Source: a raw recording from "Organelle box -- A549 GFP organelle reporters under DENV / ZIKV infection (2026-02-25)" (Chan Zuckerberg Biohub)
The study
Live A549 human lung adenocarcinoma cells, each well carrying one GFP-tagged organelle marker, were imaged in 3D every 6 h on a spinning-disk confocal in two uninfected wells, one Dengue-virus well and one Zika-virus well. Filming began a few hours after virus was added to the infected wells; no dose is given.

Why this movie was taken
It is one of 18 uninfected control fields (wells A1 and B1) for this marker, to set beside 9 Dengue and 9 Zika fields; nobody chose it for what it shows. This is well A1. Left: GFP-tagged EDC4, a marker for P-bodies, as a maximum projection that may not span the cells' whole depth, reduced in size, gamma 0.7; the brightest parts can saturate. Right: label-free phase of the same field, one plane, reconstructed from brightfield. 0.352 µm per pixel. Only 4 frames, at 0, 6, 12 and 18 h after the first, so cells can move, divide or detach unseen between them. No nuclear or infection channel is shown; bleaching, drift and focus are uncorrected. Contrast is fixed across the set.

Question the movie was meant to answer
Without virus, how do the EDC4-GFP signal and its distribution, and the cells' number, shape and arrangement, compare across the four time points?

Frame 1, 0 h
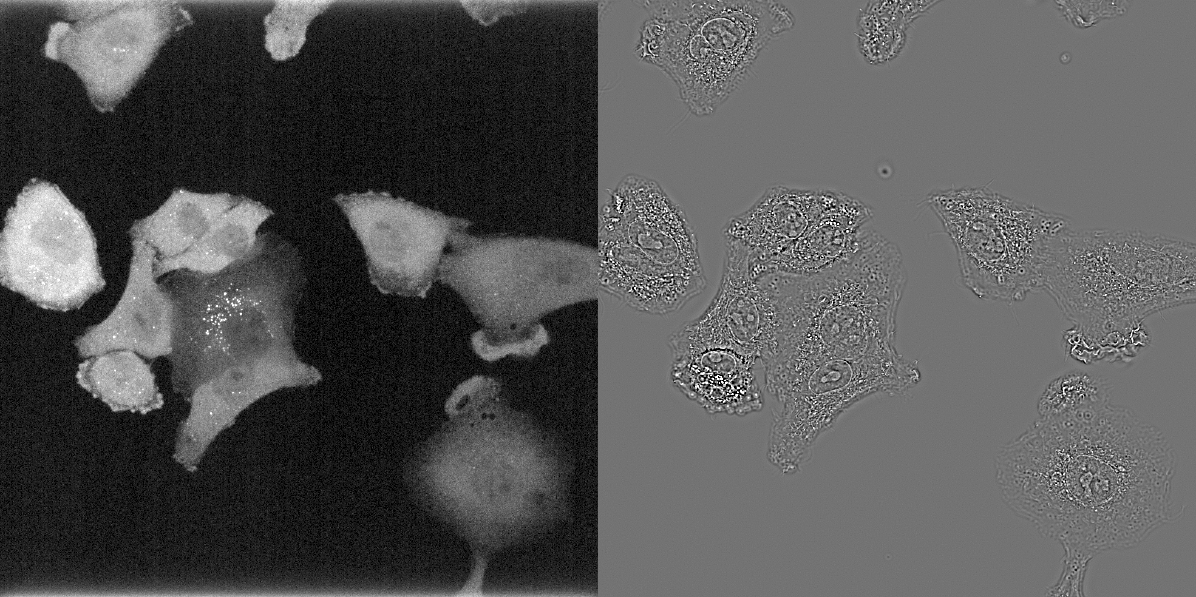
EDC4 is a scaffold of the mRNA-decapping machinery. Other work shows it linking DCP2 and its activator DCP1A to the exonuclease XRN1, and concentrating with untranslated mRNAs in P-bodies, membraneless condensates most of whose components exchange with a cytosolic pool [PMC3534667]. Flaviviruses can alter P-bodies, so these uninfected A549 cells show how much the marker and the culture vary over 18 h without virus.

At the start the culture is sparse: about fifteen cells or parts of cells, with one cluster of six and nearly three quarters of the substrate bare. They look viable and adherent, with nuclei and nucleoli clear in phase. Two cells on the other side of the field carry thick, folded margins, probably ruffling lamellae.

Most EDC4-GFP is diffuse in the cytoplasm and weaker over nuclei, with a few small puncta in most cells, probably P-bodies; the brightest cell and one at the upper edge each hold a loose group beside the nucleus. Diffuse level differs severalfold between neighbours, suggesting uneven expression, though rounder, thicker cells may also look brighter.

The large, flat cell in the cluster stands out: its diffuse pool is among the lowest, yet dozens of bright puncta crowd beside its single nucleus, well above the 3–9 P-bodies usual in mammalian cells [PMC3534667]. It may hold more EDC4 in condensates, but autofluorescent lysosomes could give the same juxtanuclear pattern, and no second P-body marker is available to decide.

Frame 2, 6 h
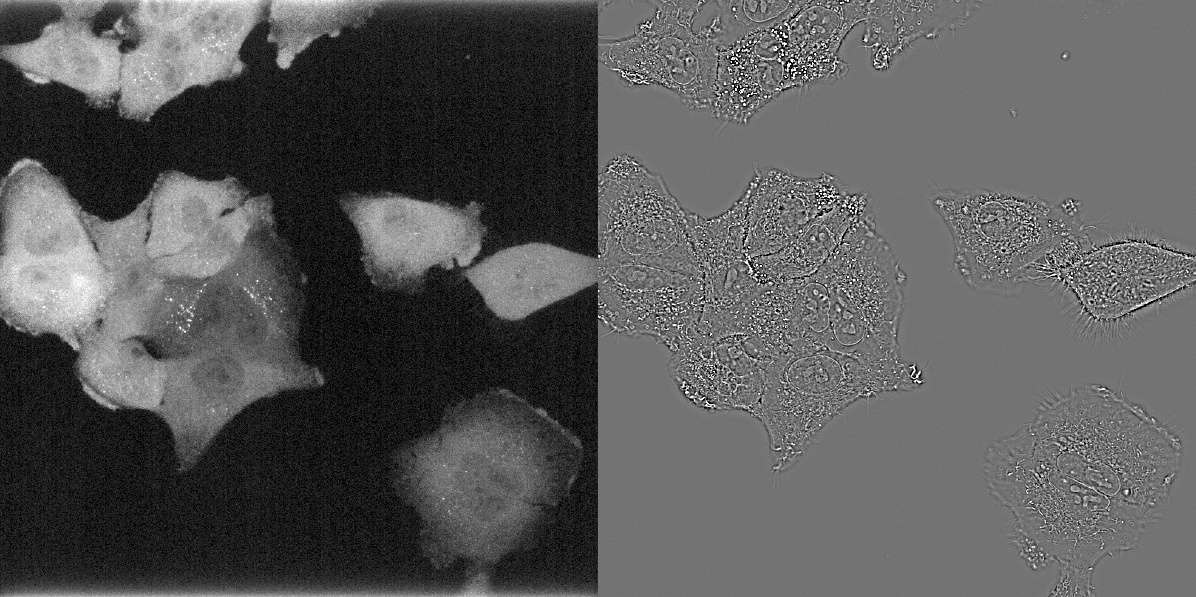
The uninfected culture is knitting together. The bright cell that stood apart at 0 h now abuts the cluster, because its slender neighbour has spread across the gap, and the small rounded cell beside that neighbour has flattened. Two nuclei now lie where that single bright cell was, and more cells occupy the upper edge; division or entry from outside could explain either.

The clearest probable division is in the broad, formerly ruffling cell: its one nucleus has become two, pressed side by side in phase. The dim, flat cell also had one nucleus and now holds two, with puncta on either side and no clear border, so it has probably divided too. In U2OS cells P-bodies dissolve at mitosis and reform in the daughters without memory of the mother's number [PMC3534667]. Dozens of puncta on both sides would therefore mean heavy reassembly, or lysosomes passed on intact.

Elsewhere puncta are thinner on the ground than at 0 h, but a bright upper-edge cell with two nuclei and its neighbour carry clear juxtanuclear groups. The pattern is therefore not unique to the dim territory.

Both ruffling cells have lost their folded margins. The broad one stays spread; the other is compact and fringed with probable retraction fibres, suggesting contraction, perhaps during migration or around mitosis. Its brighter diffuse EDC4 may simply reflect greater thickness.

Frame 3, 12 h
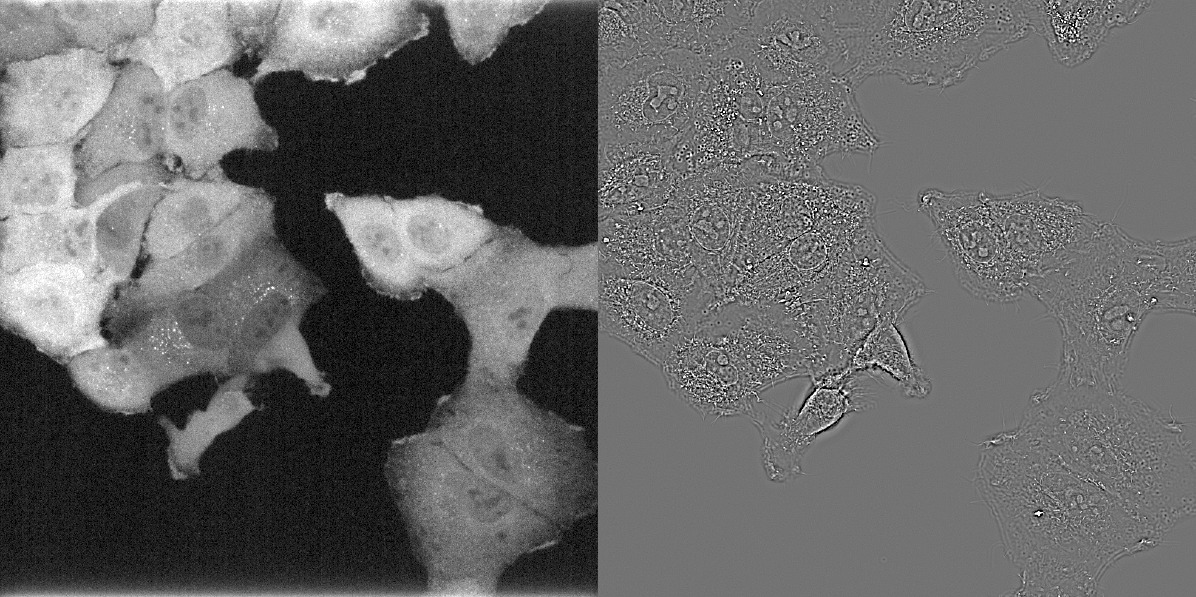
The uninfected culture is closing up through migration, spreading and probable division. Cells that hugged the upper edge have evidently moved in and merged with the cluster, making a nearly continuous sheet that squeezes the slender cell between its neighbours. Two new places suggest division: the bright cell next to the fringed one now has two similar nuclei and a border between them, and the flat cell beneath the dim one has given way to two small, thick, phase-bright cells, probably young daughters. In the broad lower territory a straight border now separates the two nuclei already present at 6 h, which fits two daughters. No mitosis was caught, so rearrangement remains possible.

The compact, fringed cell has spread again and touches cells on both sides. Its EDC4-GFP does not dim as it flattens, staying about level while several neighbours brighten by roughly a quarter or more, so thickness is at most part of its earlier brightening.

The dim territory keeps two nuclei, each with its own punctate group, still without a clear border. These groups have lasted 12 h, although individual puncta cannot be tracked. The two upper-edge cells that have joined the sheet also still carry juxtanuclear puncta, so such groups can last 6 h there too. Elsewhere bright puncta are now rare, and the bright left-hand cells no longer show an obvious group.

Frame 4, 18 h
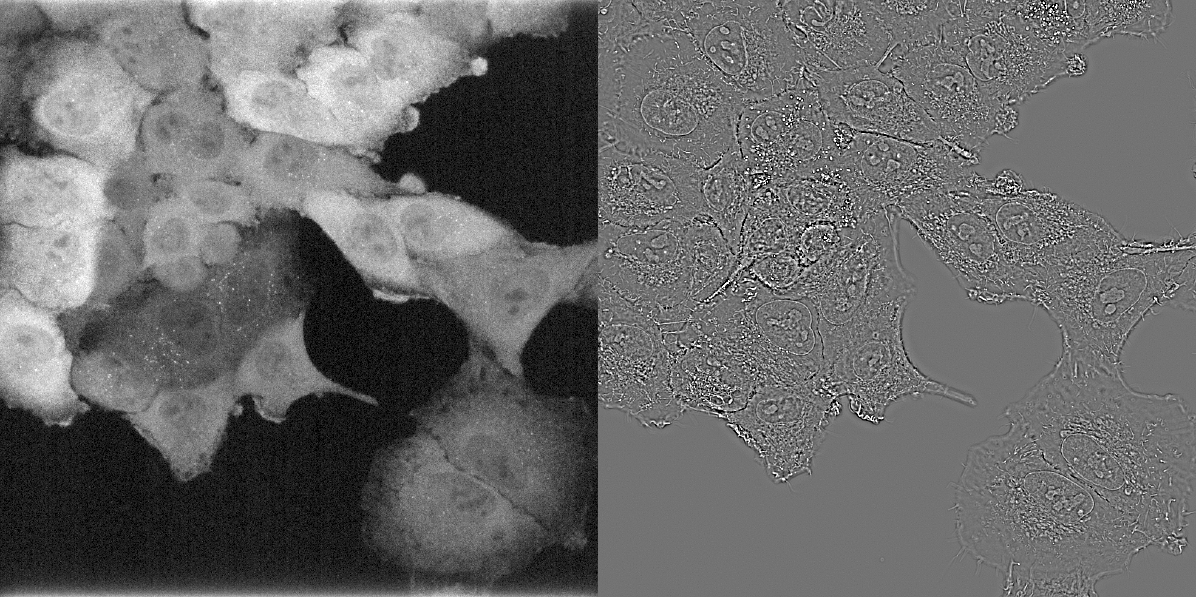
The uninfected sheet keeps advancing and has now joined the bright pair to the cluster. A cell from the cluster reaches across to the pair, while bright neighbours press in from the upper edge, so the gap is now a bay. Cells cover about 62% of the field against 29% at 0 h, and their number has roughly doubled, through division and probably entry.

The two small, thick cells below the dim territory have flattened and show clear nuclei, and one trails a long, tapered process. This supports young daughters respreading after mitosis. Above that territory, formerly spread cells are compact, with two small bodies of similar diffuse EDC4-GFP beside them, one round and about 13 µm wide, the other oval, about 19 by 11 µm. These are probably new daughters, though detachment or early death is possible.

A faint line between the dim territory's nuclei now favours two cells. Their punctate groups persist for 18 h but have faded: only about a fifth as many bright puncta remain as at 0 h. Elsewhere EDC4 stays diffuse and unequal between cells, and bright puncta are almost gone, including those of the upper-edge pair. Diffuse signal has not fallen below its 0 h level, so simple bleaching of all the GFP is an unlikely cause. A real loss of P-bodies, selective fading of lysosomal autofluorescence, or a change in focus or projected depth could each contribute.

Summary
EDC4 scaffolds the mRNA-decapping machinery, which gathers with untranslated mRNA in P-bodies. Other work shows most P-body components exchanging with the cytosol [PMC3534667]. In these uninfected A549 cells, EDC4-GFP remained mostly cytoplasmic and diffuse, weaker over nuclei, with severalfold differences between neighbours. Bright puncta, already few in most cells, became rarer with time.

The culture changed strongly. At 0 h about fifteen cells or parts of cells lay sparsely, two with probable ruffling margins. By 6 h spreading had joined a bright cell's territory to the cluster, the broad cell and the dim cell each had two nuclei in place of one, and one formerly ruffling cell had contracted, leaving probable retraction fibres. By 12 h it had spread again, upper-edge cells had merged with the cluster, and new paired nuclei or borders suggested division in several territories. By 18 h the sheet had reached the bright pair, two small thick cells had flattened, and cell number had roughly doubled. One dim territory kept conspicuous punctate groups throughout, although they faded by 18 h.

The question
The movie answers this partly. The diffuse EDC4-GFP pattern is the same in all four frames: cytoplasmic and uneven between cells, with a median level that rises modestly to 12 h and then eases. The puncta are not constant. After subtracting noise, bright puncta fall from about 40 per 10,000 µm² of cell area at 0 h to 23, 11 and 2 at 6, 12 and 18 h. They fall both in the dim territory and outside it, and three other uninfected fields from the two wells also decline. Juxtanuclear groups also occur in the brightest cell and an upper-edge cell at 0 h, and in upper-edge cells at 6 and 12 h. The cause is not shown: P-body loss as the culture fills in, selective fading of autofluorescent granules, and focus or projection depth all remain possible. Fewer puncta in infected wells would therefore need a time-matched uninfected comparison.

Cell number roughly doubles between 0 and 18 h and covered area rises from 29% to 62%, so isolated cells and a small cluster become a largely connected sheet with remaining gaps. Individual cells contract and spread. Six-hour gaps leave division, entry and rearrangement incompletely separated. Thickness, saturation, projection depth and bleaching limit intensity comparisons, and fields of one well are not independent replicates.

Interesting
1. The dim territory combines one of the lowest diffuse signals with the most conspicuous puncta. The broad cell is nearly as dim but has few, so weak expression alone does not explain them. The groups reappear in both halves after a probable division, whereas P-bodies in U2OS cells dissolve at mitosis and reform without memory of the mother's number [PMC3534667]. Inherited autofluorescent lysosomes would fit more simply, but EDC4 condensates could have reformed. DCP1A and LAMP1 staining, an untagged control, and cycloheximide, which usually dissolves P-bodies, would help decide.

2. Probable sisters have similar diffuse levels: the bright pair at 12 and 18 h and the dimmer pair below. Expression level may be inherited through division, making lineage a source of variation in virus comparisons. Confidence is moderate, since no division was caught and sisters share thickness. Imaging every 10 minutes with a volume marker would test it.

3. Several nuclei at 12 and 18 h contain darker spots matching nucleoli in phase. Some EDC4-GFP, or a cleaved GFP fragment, may occupy the nucleoplasm, although cytoplasm above and below could contribute. Confidence is low to moderate. Single confocal planes, fractionation with a GFP blot, and blocking nuclear export would distinguish these.

